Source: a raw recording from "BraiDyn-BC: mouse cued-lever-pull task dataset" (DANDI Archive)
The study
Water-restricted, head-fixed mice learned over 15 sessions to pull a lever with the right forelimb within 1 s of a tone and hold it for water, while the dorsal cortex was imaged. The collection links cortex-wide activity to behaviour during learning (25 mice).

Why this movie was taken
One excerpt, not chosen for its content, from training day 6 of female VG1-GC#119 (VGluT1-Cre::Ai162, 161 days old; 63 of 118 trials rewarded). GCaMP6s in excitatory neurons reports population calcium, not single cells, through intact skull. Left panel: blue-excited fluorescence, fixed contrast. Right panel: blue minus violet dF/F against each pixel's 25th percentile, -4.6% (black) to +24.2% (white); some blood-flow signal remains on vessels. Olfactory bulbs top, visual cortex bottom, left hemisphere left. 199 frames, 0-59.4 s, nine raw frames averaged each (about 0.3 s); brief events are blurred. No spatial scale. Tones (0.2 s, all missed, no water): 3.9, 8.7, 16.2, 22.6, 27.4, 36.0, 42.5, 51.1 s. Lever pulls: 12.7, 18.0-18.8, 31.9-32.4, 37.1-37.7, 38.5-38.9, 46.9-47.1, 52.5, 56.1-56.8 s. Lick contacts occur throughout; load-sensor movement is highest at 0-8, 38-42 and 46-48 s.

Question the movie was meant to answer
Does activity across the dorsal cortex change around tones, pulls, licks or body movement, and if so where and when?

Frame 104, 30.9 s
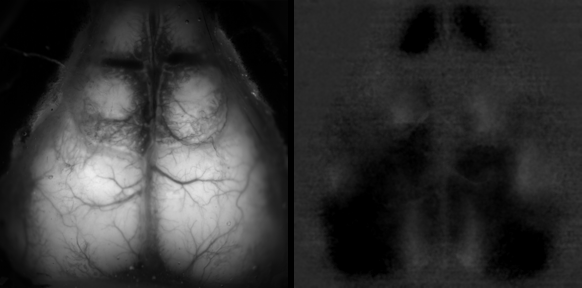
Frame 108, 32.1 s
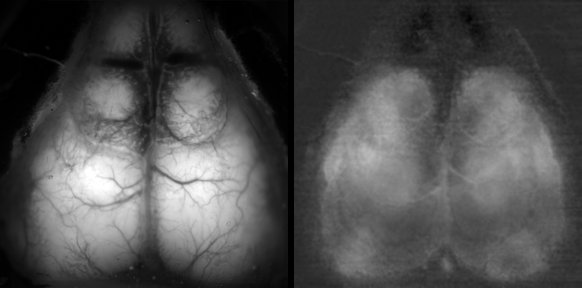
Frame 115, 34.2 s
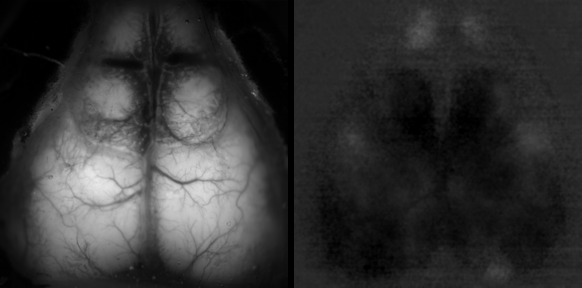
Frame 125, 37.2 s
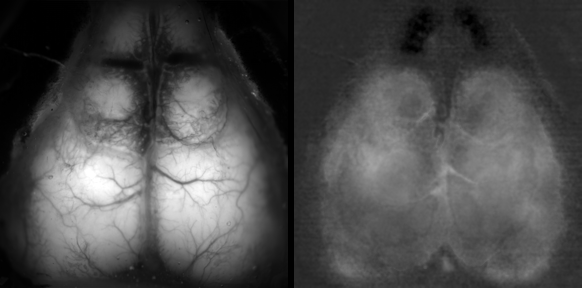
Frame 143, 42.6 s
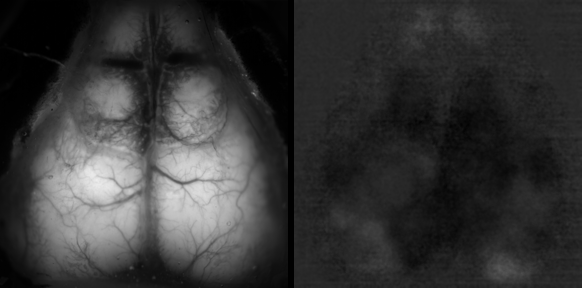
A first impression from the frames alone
Two ways into a surge: a midline start before pulls that coincide with licking, a frontolateral start before pulls that lag licking or have no lick. Seen: paired midline strips precede the pulls at 31.9 s (strips 30.3 s), 37.1 s (34.8 and 36.0 s) and 56.1 s (54.9-55.8 s), and in all three the licks begin within about 0.1 s of the pull. Frontal or frontolateral cortex leads before the pulls at 18.0 s (no lick), 46.9 s (licks from 45.6 s) and 52.5 s (licks from 51.5 s). Inference: the starting region may mark different action plans or internal states, such as a learned pull-and-lick unit against face-led movement. Strong caveats: three cases each, sorted after the fact; the final rise at 31.8 s still includes frontal cortex; a weak strip accompanies frontal onset at 50.4 s; strips at 42.9 s lead to no pull; a faint midline wedge at 11.7 s precedes licks that lead the pull by 0.6 s.

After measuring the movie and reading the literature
Midline cortex flashes do not sort lever pulls
Brief paired flashes of activity along the back midline of a mouse's cortex are real and came before three lever pulls made together with licks, but on two later days of the same mouse they came mostly as an action began and did not reliably show whether pull and lick would start together.

Not tested: pupil, face video, whole sessions and full frame rate were unavailable, so what causes the midline flashes is open.

The paired strips beside the posterior midline, where retrosplenial cortex lies, are real. At 30.3, 34.8, 36.0 and about 55 s they stand 2.7-4.6% above neighbouring parietal cortex on both sides, in blue light, while violet estimated from the two panels stays flat. That makes population calcium activity the likely source, although at 30.3 s the signal fills the midline and a vessel share is not fully excluded.

They do not begin one kind of action. The 30.3 s strip is one frame long and is gone for over a second before a surge in which frontal and lateral cortex rise too. Of 11 strip peaks in this minute, 4 come only before an action, as expected by chance (4.1); 5 are at an action onset and 3 soon after a tone. Frontal cortex is raised at 4 of the 11.

The frontolateral group is mostly a matter of what is called the start. In 2 of 3 cases the frontal rise coincides with licks that precede the pull by about a second. Aligned to the first action, this clip still separates 3 coincident pulls from 4 others (exact p 0.029), but the groups were chosen after viewing and the split vanishes if neighbouring cortex is not subtracted (p 0.86).

In the same mouse on days 13 and 15 strip level before 24 pulls is unrelated to lick-pull lag (rho 0.10, p 0.64). Seventeen coincident against 8 other actions differ little (p 0.67). One looser cut, with only 2 lagging actions, favours the reader (p 0.040); raw retrosplenial signal goes the other way (p 0.027). Lagging pulls are few, so a weak or day-6-only link remains possible.

One result goes against calling the strips merely spontaneous. On days 13 and 15, 13 of 16 peaks, and in mouse #99, 6 of 9, sit at an action onset. A resting mouse shows 10 peaks, none near its single recorded action, though unrecorded movement may accompany them. The strip is best read as a recurring retrosplenial pattern with several occasions, one of them action onset in trained mice. A change with training is an unplanned lead from three minutes of one mouse.

The dataset paper, in the passages read, averages one session around the pull and does not sort pulls this way. Localised retrosplenial bursts are known resting motifs (PMC12871110), and pull prediction including retrosplenial cortex is known (PMC9671502).

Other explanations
1. Two action-preparation modes (reader). For: the 3 vs 4 split here (p 0.029, post hoc), p 0.040 with 2 lagging cases at one lag cut, day-13 onset RSP-ALM higher for coincident (p 0.045). Against: null at the 0.15 and 0.25 s cuts (p 0.23-0.71); without neighbour subtraction the later days reverse (-0.19 vs 1.90, p 0.027); day-15 onset p 0.73 and day-6 p 0.40. About 7%.
2. Arousal or stillness state: 45 of 54 strip peaks come with lateral visual cortex below its median. Against: 24 of 54 peaks sit at a lick/pull onset (5, 7, 6, 6, 0 in the movies with many actions or rest; the sixth has 1 of 8; total 25). Pupil not tested. About 10% as sole cause.
3. Tone response: 3 of 11 day-6 peaks follow a tone within 0.7 s (p 0.028 uncorrected); not seen in the others (2 of 43). Strips at 30.3, 34.8 and 55.2 s have no tone. About 3% as sole cause.
4. Blood flow, motion or processing: thin vessels brighten at surge onset (frames 107, 153, 172), and the subtraction could create signal. Against: strips are in blue alone, broad and flat in estimated violet. A vessel share at 30.3 s, and at action onsets, is not fully excluded. About 5%.

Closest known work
Nearest opened: PMC12871110 (passages), resting mouse wide-field motifs including a localised retrosplenial burst (motif 1) and a parietal-retrosplenial motif (motif 10), with cortex-behaviour correlation in the second before forepaw movement. Same: the spatial event. Differs: genotype comparison, no pull-lick lag. 
PMC9671502 (passages): self-initiated lever pulls decoded seconds ahead, including from retrosplenial cortex. Differs: no leading-region classes. 
PMC10592480 (passages): anterolateral frontal variance high at rest, falling before locomotion. 
PMC10120783 (passages): pre-locomotion M2 activation. 
PMC13313688 (passages): RSC first to discriminate context after a whisker stimulus in a lick task. 
PMC10255067 (abstract in search only, a check, not opened): ALM neurons in licking and forelimb movement.
Left as new: only the lick-lag sorting, which did not hold.

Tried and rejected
Two alignments, four windows, three measures, four ROI definitions and three lag cuts, uncorrected. Results for and against are both given above. My first count, that no day-13 or day-15 strip peak was followed by an action at 0.3-2.3 s, was misleading: most of those peaks are at the action onset itself. Rise-order analysis is noisy; lick-only surges at 21.5 and 25.9 s also start with frontal or lateral cortex. Positive control: event averages show the action-locked rise of RSP and ALM. Excerpting and averaging: one minute per session and 0.3 s frames mean the 3 vs 4 split could be produced by the choice of minute, and order differences under about 0.3 s cannot be trusted; strips themselves last 1-5 frames and are too large and bilateral to be an averaging effect. Clipping at -4.6% affects bulb and visual ROIs, not strips. ROIs in other mice were only shifted by hand.

